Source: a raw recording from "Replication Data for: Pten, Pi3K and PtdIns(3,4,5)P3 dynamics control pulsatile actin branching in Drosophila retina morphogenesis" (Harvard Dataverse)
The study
The authors film living Drosophila retinas (pupal, inferred; exact age not recorded) by confocal microscopy, with reporters of junctions, F-actin, myosin II, Abi, PIP3, Rac1, Pi3K and Pten. Wild-type eyes are compared with pten, Pi3K21B and Rac1 Rac2 mutants, Rac1 overexpression and Pi3K-CAAX clones. Pi3K makes PIP3 and Pten removes it.

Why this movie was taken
It is one of several wild-type F-actin recordings, presumably a reference for the altered genotypes. Grey is Utrophin::GFP, which reports F-actin. Single panel, face-on view of ommatidia. In general, each ommatidium has four cone cells inside two primary pigment cells, surrounded by lattice cells and bristles; nothing is labelled here. 60 frames, 60 s apart, 0 to 59 min; time 0 is the first deposited frame, not a developmental time. 0.106 µm per pixel. No stimulus is recorded. Frames are z-aligned, Gaussian-smoothed z projections at one fixed contrast, so depth is lost. The eye is curved and the slab thin: dark edges, changing visible area or overall fading may be focus drift or bleaching, and whole-field jumps are probably stage, focus or animal movement.

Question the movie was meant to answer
How is F-actin distributed in the wild-type retina over about an hour, and does it change, where and on what time scale?

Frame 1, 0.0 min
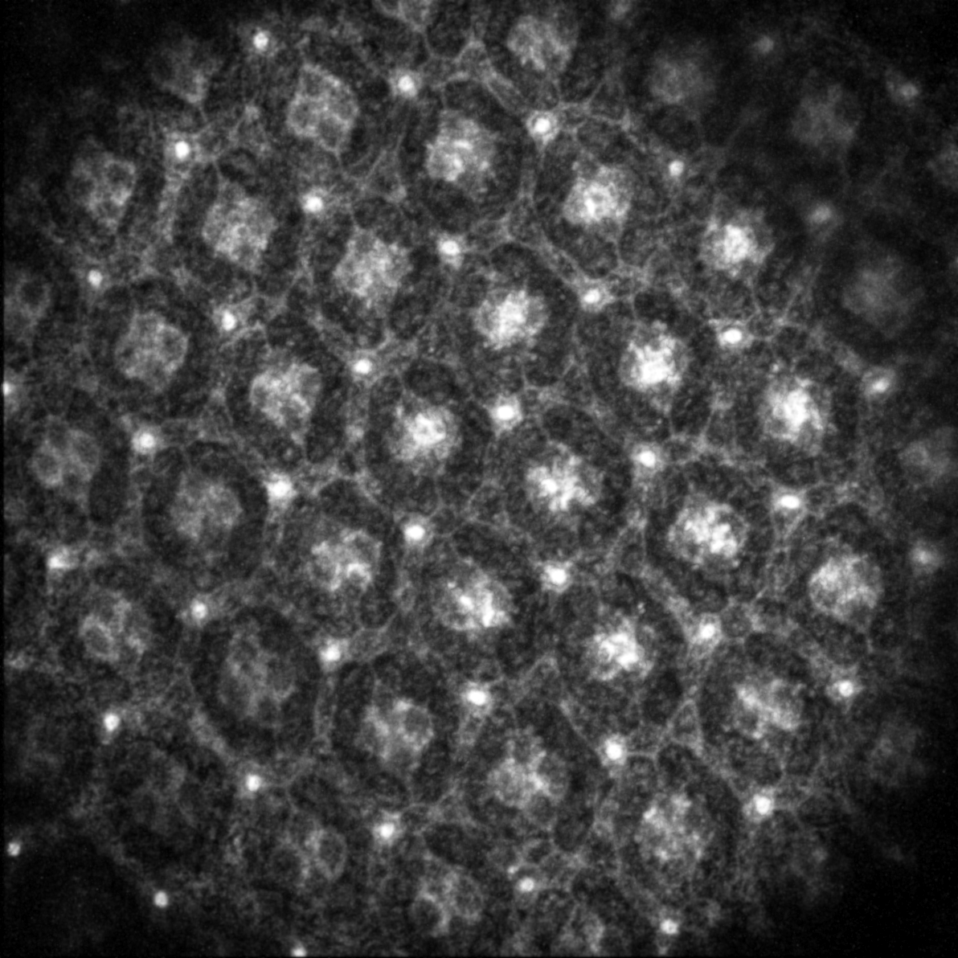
The fly retina is an epithelium of repeating ommatidia, and its shape depends on how each cell type balances actin-driven expansion against actomyosin contraction. Utrophin::GFP here reports F-actin. The cell types are assigned from known anatomy. Each ommatidium has an F-actin-rich core, where the four cone cells sit, and an F-actin-poor ring, the two primary pigment cells around them. Thin actin-lined lattice cells fill the spaces between ommatidia, and the compact, very bright spots recurring at lattice corners are probably bristle cells, whose actin is densely bundled.

In other work on the pupal eye, lattice cell contacts oscillate between contraction and growth, and medioapical actomyosin pulses in lattice cells and primary pigment cells (PMC12848579). Branched actin, built through Rac1 and the Abi-containing WAVE complex, is thought to oppose the contraction. PIP3, made by Pi3K and removed by Pten, could tune that balance. This wild-type hour should show where F-actin normally turns over, and how fast.

At the start, the pattern is already established: cores and bristles repeat regularly, so major cell sorting looks largely done. Core actin is clumped and mesh-like, suggesting a cone cell apical network beyond junctional belts, although photoreceptor actin just beneath could add to this projection. Cores at the edges look dimmer and show separate cell outlines, but the curved eye probably samples them at another depth. One frame cannot reveal pulsing.

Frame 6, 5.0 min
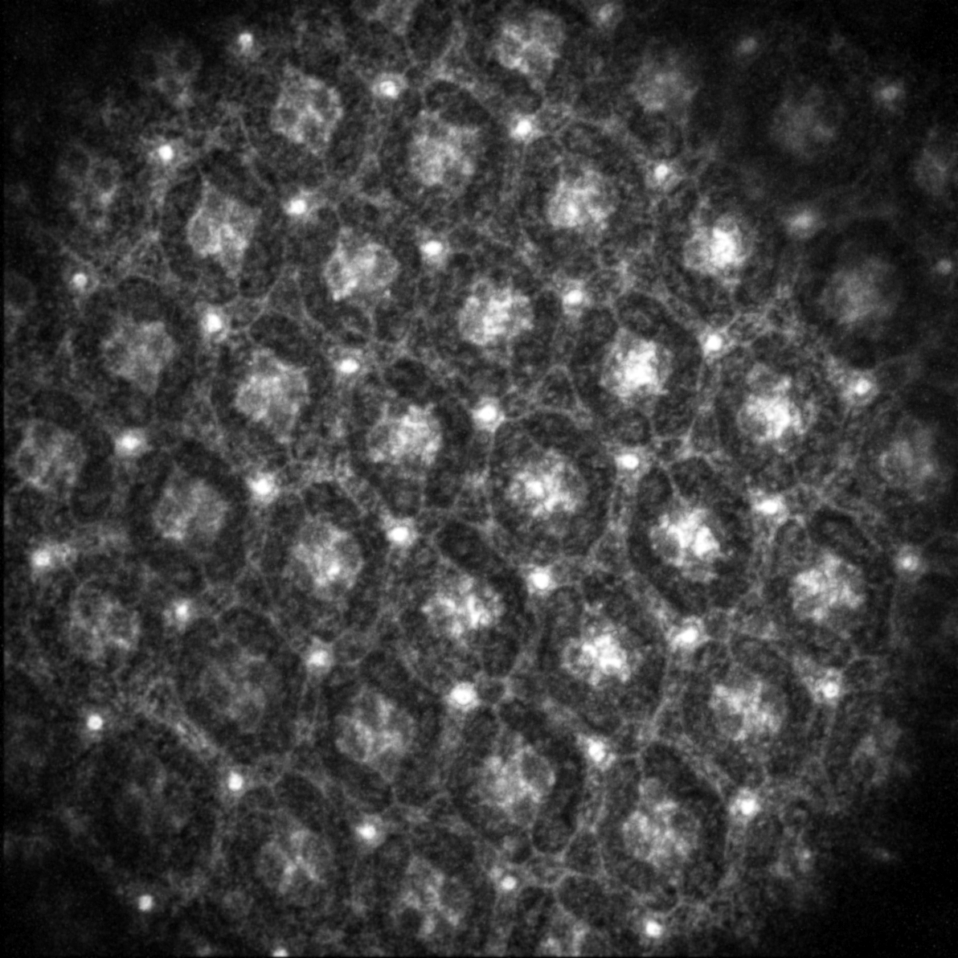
The primary pigment cells are remodelling their apical F-actin within minutes, and not in step across the eye. At first most carry a fine actin speckle. By 3 to 5 min a few ommatidia in the central-lower field have pigment cells that are clearly darker, with sharp outlines, while adjacent ommatidia stay speckled. This patchiness argues against focus drift or bleaching alone, although local tilt could contribute. So "F-actin-poor" needs refining: pigment cell actin is sparse but variable. Probably a thin medioapical network assembles and disassembles in each cell; whether it recurs as pulses needs more time.

Cone cell clumps also rearrange from one minute to the next, and the cores stay actin-rich, which suggests turnover without net loss. Some lattice cells briefly brighten or thin, but no lasting contact change is clear. Bristle actin stays compact and bright, as expected of stable bundles. The roughly 2 µm shift shared by all ommatidia is tissue or stage movement, not cell rearrangement.

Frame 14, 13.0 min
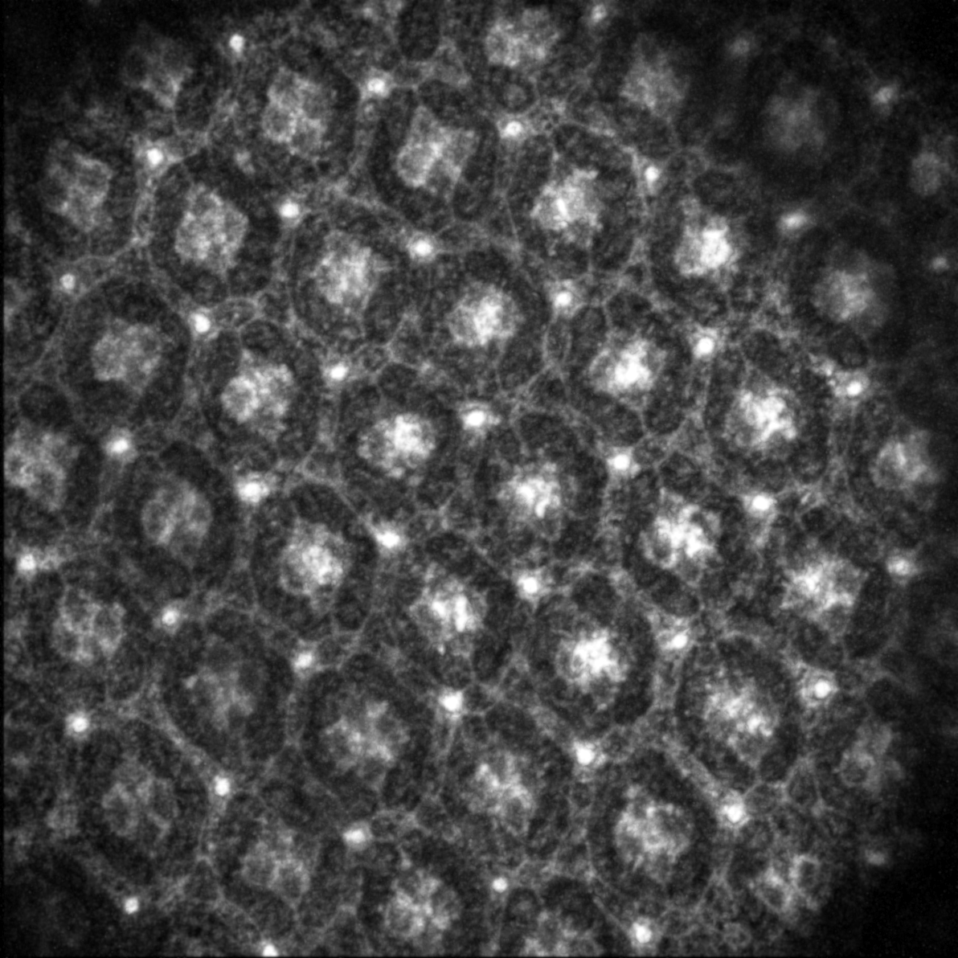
The primary pigment cells keep remodelling their sparse apical F-actin, and some of them now pass through a second sparse phase. Three ommatidia in the lower field that were sparse near 2 to 4 min fill with speckle by about 6 to 8 min and turn sparse again at 12 to 13 min, roughly 9 min after the first episode. Others follow a different course. One ommatidium near the centre that was speckled at 5 min darkens and gains crisp outlines by 7 to 10 min, while its neighbour to the right, dark at 5 min, regains speckle by about 7 to 8 min and keeps it. Loss and regain side by side favour local, reversible network turnover over several minutes, probably a shifting balance of assembly and disassembly. A single interval does not establish a regular pulse, and small depth differences could still exaggerate the contrast.

Cone cell actin keeps reshuffling its bright clumps while the cores stay strong, so turnover there still looks balanced. Lattice cells vary in actin density between frames, without a clear lasting exchange of contacts, and bristle bundles persist. Cores along the left margin become clearer, most likely because the focal plane shifted there rather than because they gained F-actin.

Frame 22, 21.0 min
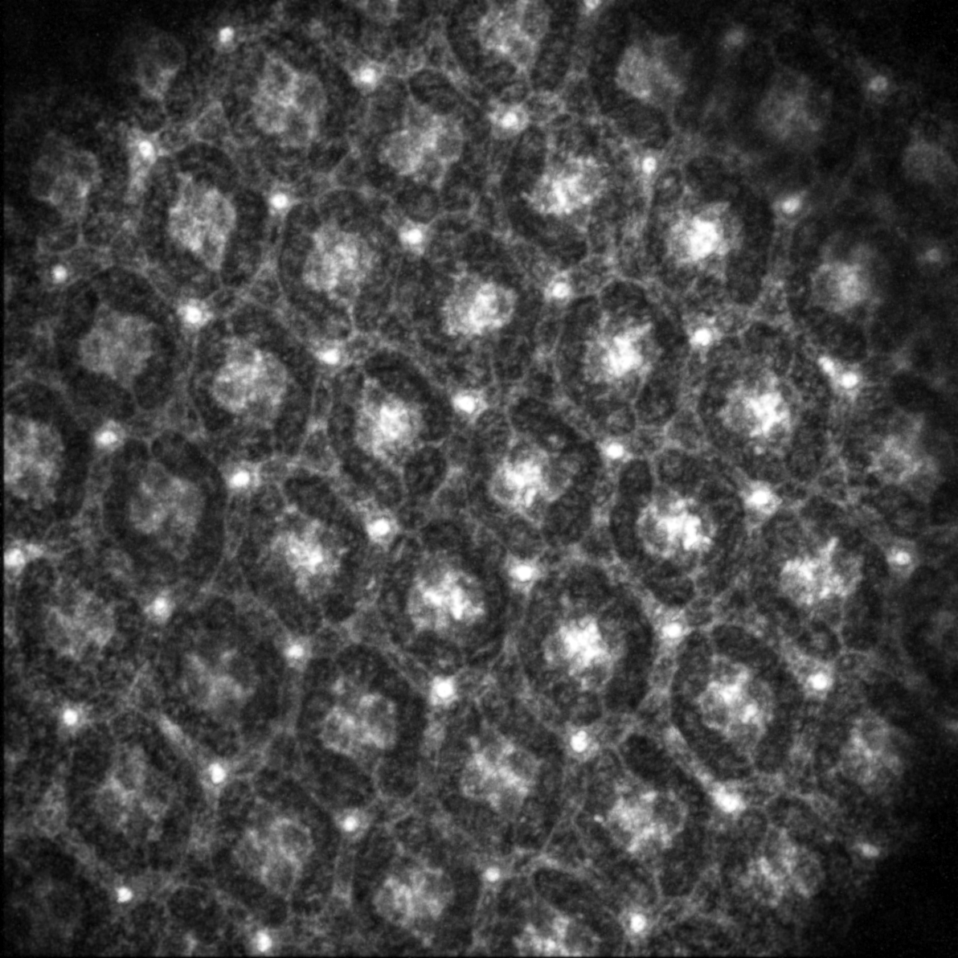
The primary pigment cells keep cycling between sparse and denser apical F-actin, and single ommatidia go through both phases. Up and to the right of the centre, one ommatidium's pigment cells lose most of their speckle and gain sharp outlines by 14 to 17 min, then regain speckle by 18 to 20 min. Its neighbour below and to the left is sparsest around 18 min, as is one up and to the left, so adjacent ommatidia can also thin within a minute or two of each other. The low-actin phase can thus last only a few minutes. That supports local assembly and disassembly of a medioapical network, possibly driven by a changing balance of Rac1-type branching and myosin contraction, neither reported here. The whole field jumps by about 0.7 µm and dims slightly between 16 and 17 min, so depth may add to the thinning seen just after. A fixed period or a travelling wave is not established.

Cone cells reshuffle their actin clumps without obvious net loss. Lattice cells' actin bands thicken and thin, but I see no lasting neighbour exchange, and bristle bundles persist. The pattern therefore stays stable while its actin turns over.

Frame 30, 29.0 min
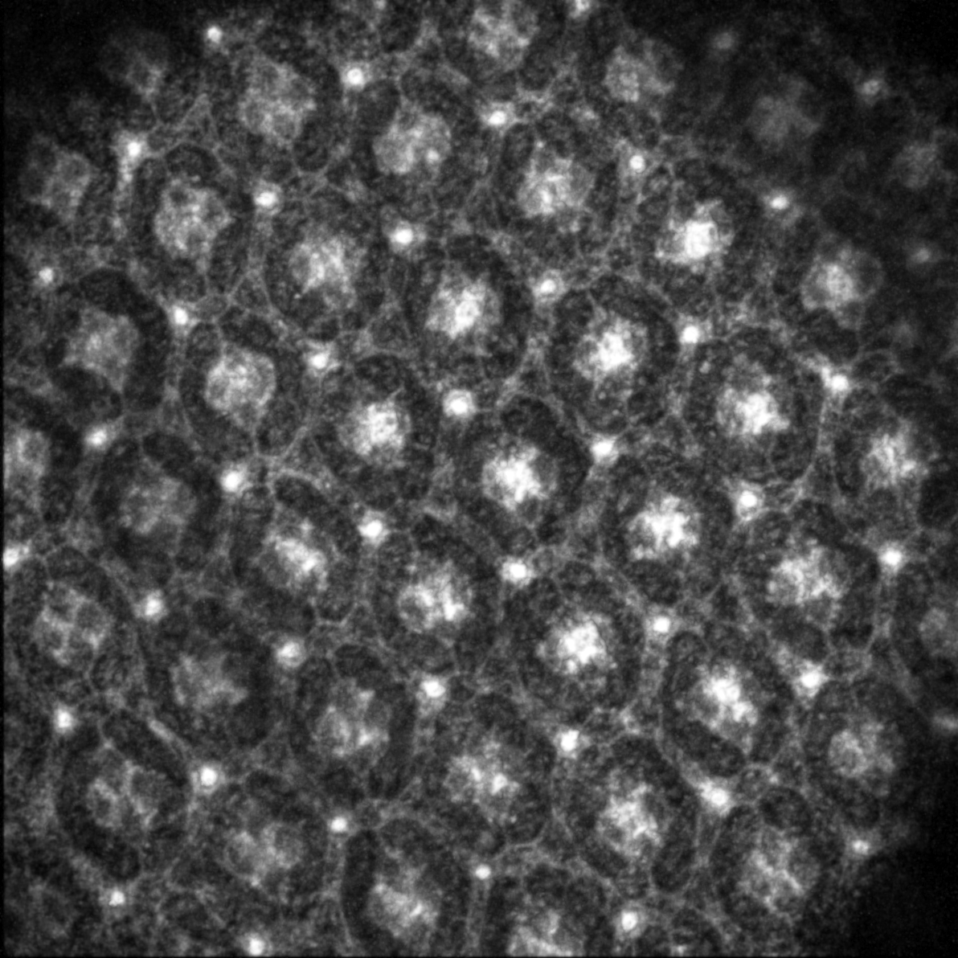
The primary pigment cells go on exchanging sparse for denser apical F-actin, and in several ommatidia the sparse phases now return at similar intervals. One below the centre was sparsest near 3, 12 and 22 min, one above and right of the centre near 7, 16 and 26 min, and a central one near 9, 18 and 27 min. This points to a recurring cycle of about 9 to 10 min, run at different phases in different ommatidia rather than by one shared clock. A medioapical network that repeatedly contracts or disassembles and then regrows would behave this way; in other work, medioapical actomyosin in these cells pulses (PMC12848579). Not every ommatidium is regular: right of centre, one stays dark and sharply outlined from 21 to 26 min, then fills with speckle by 28 min. The two pigment cells around one core can also differ in actin density, so control may lie within each cell; local tilt remains an alternative.

Central cone cells keep reshuffling dense actin. Near the left edge, some cores now resolve into separate cone cell outlines, either because medial actin thinned or because the focal plane shifted. Lattice actin fluctuates without a clear lasting neighbour exchange, and bristle bundles persist.

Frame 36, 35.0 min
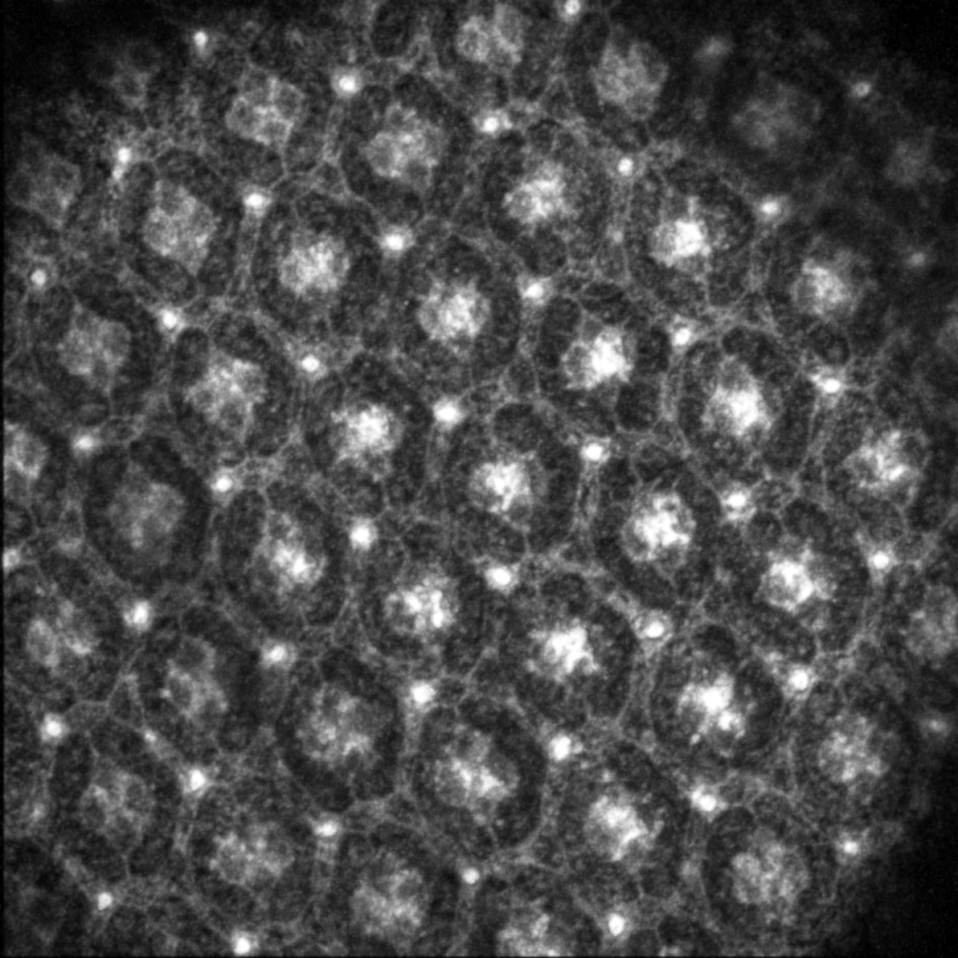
The primary pigment cells keep alternating between sparse and denser apical F-actin, with ommatidia at different phases. Right of centre, the ommatidium that had refilled with speckle by 28 min thins again around 32 to 34 min and partly regains speckle by 35 min. Its second sparse phase shows that the change recurs in the same cells, though less regularly than elsewhere: below the centre another ommatidium is sparse again at 32 to 33 min, about 10 min after its last episode. The lower-right neighbour of the first goes from dark to more speckled by about 31 to 32 min. In the lower field, one ommatidium becomes crisp and dark by 35 min while those to its right and lower left fill in. Opposite changes in some neighbours fit local assembly and disassembly better than a field-wide focus change, although tilt could modify them.

Cone cells reshape their bright actin clumps each minute while central cores stay strong. Lattice bands change in density without a clear lasting contact exchange, and bristle bundles persist.

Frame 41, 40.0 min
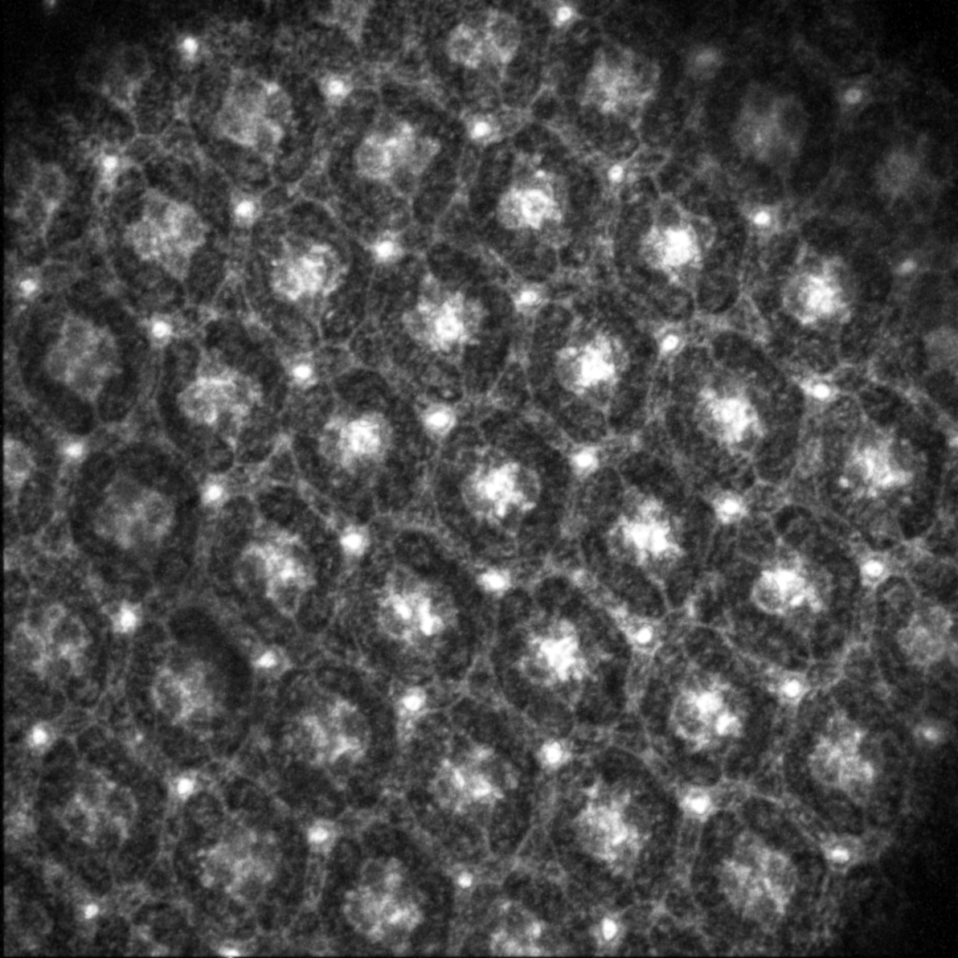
The primary pigment cells keep losing and rebuilding their sparse apical F-actin, and part of this control appears to act within a single cell. Right of centre, one ommatidium's pigment cell has rounded, very actin-poor patches beside the cone cells from 35 to 37 min, 3 to 4 µm wide and separated by denser actin, and these mostly fill with speckle by 38 to 40 min. Meanwhile, its lower-left neighbour goes the other way, speckled at 35 to 36 min and darker with sharper outlines by 38 to 40 min, as does the neighbour to its right. Patches this small are hard to explain by tilt alone, so they probably mark local disassembly, or contraction that gathers the network elsewhere in the cell; myosin is not reported here. In the lower field, the ommatidium that was crisp at 35 min refills by 40 min.

The lattice cells also remodel. Right of and below the centre, the lattice contact running up to a bristle gains roughly a sixth more F-actin between 35 and 39 min and is still bright at 40 min. This could be a burst of branched actin that expands the contact or an actomyosin cable that shortens it, which F-actin alone cannot separate. No neighbour exchange is clear.

Cone cells keep reshaping their dense actin without obvious net loss, and bristle bundles persist.

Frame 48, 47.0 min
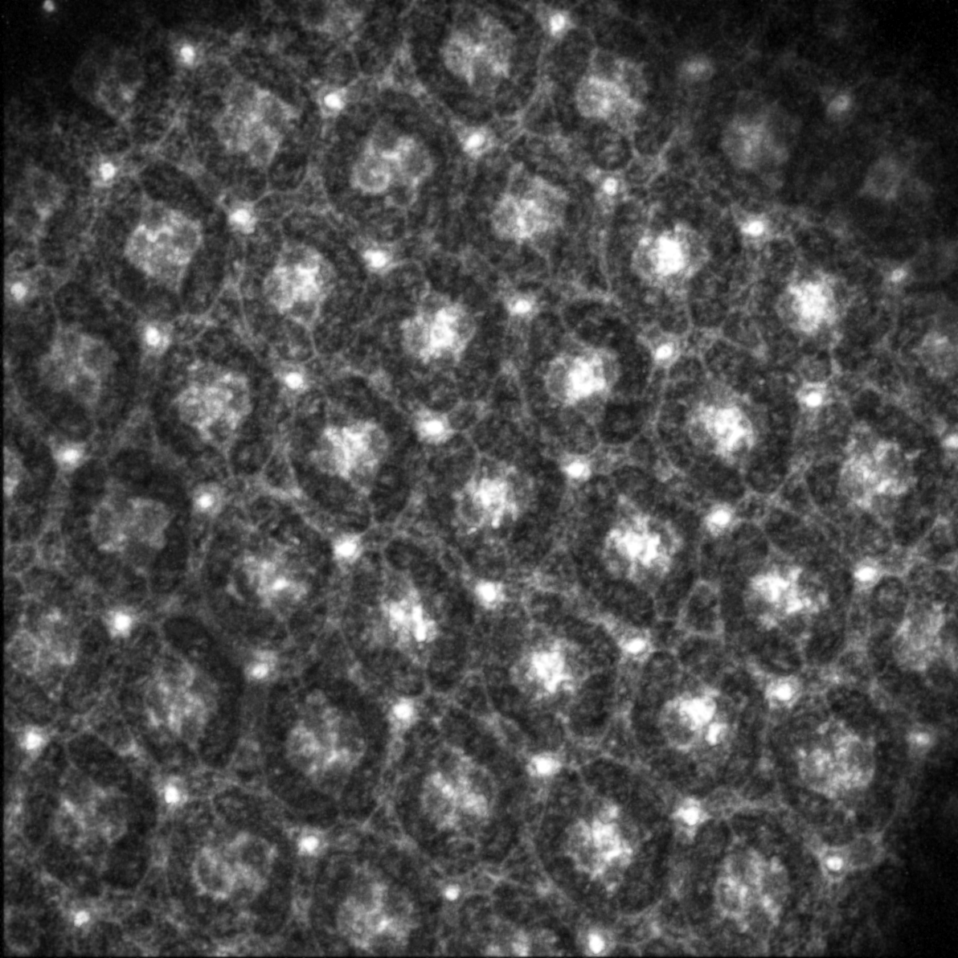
The primary pigment cells continue their local, out-of-step remodelling of apical F-actin. The ommatidium just below the field centre starts dark and becomes more speckled by 45 to 47 min, while its neighbour to the right goes from speckled to darker and sharply outlined. Up and to the right of centre, one pigment cell develops a very actin-poor, rounded patch beside the cone cells by 46 to 47 min, at the end where it meets its partner, while the rest of the ring keeps more speckle. This is the same ommatidium that opened such patches at 35 to 37 min, so the event recurs there after about 10 min. The recurrence strengthens the case for a cycle within single cells, probably local disassembly or contraction that draws the network aside, but it is not an independent second case, and an organelle or fold at that end could also exclude actin.

Lattice cells now show a similar contrast: right of centre, one small, roughly triangular cell becomes visible by 45 to 46 min and is clear at 47 min, with a dark interior and bright edges where actin had looked diffuse. It probably lost medial actin while keeping or gaining junctional actin, though a slight depth change could also reveal its outline; no neighbour exchange is evident.

Cone cell clumps keep reshuffling, and bristle bundles persist.

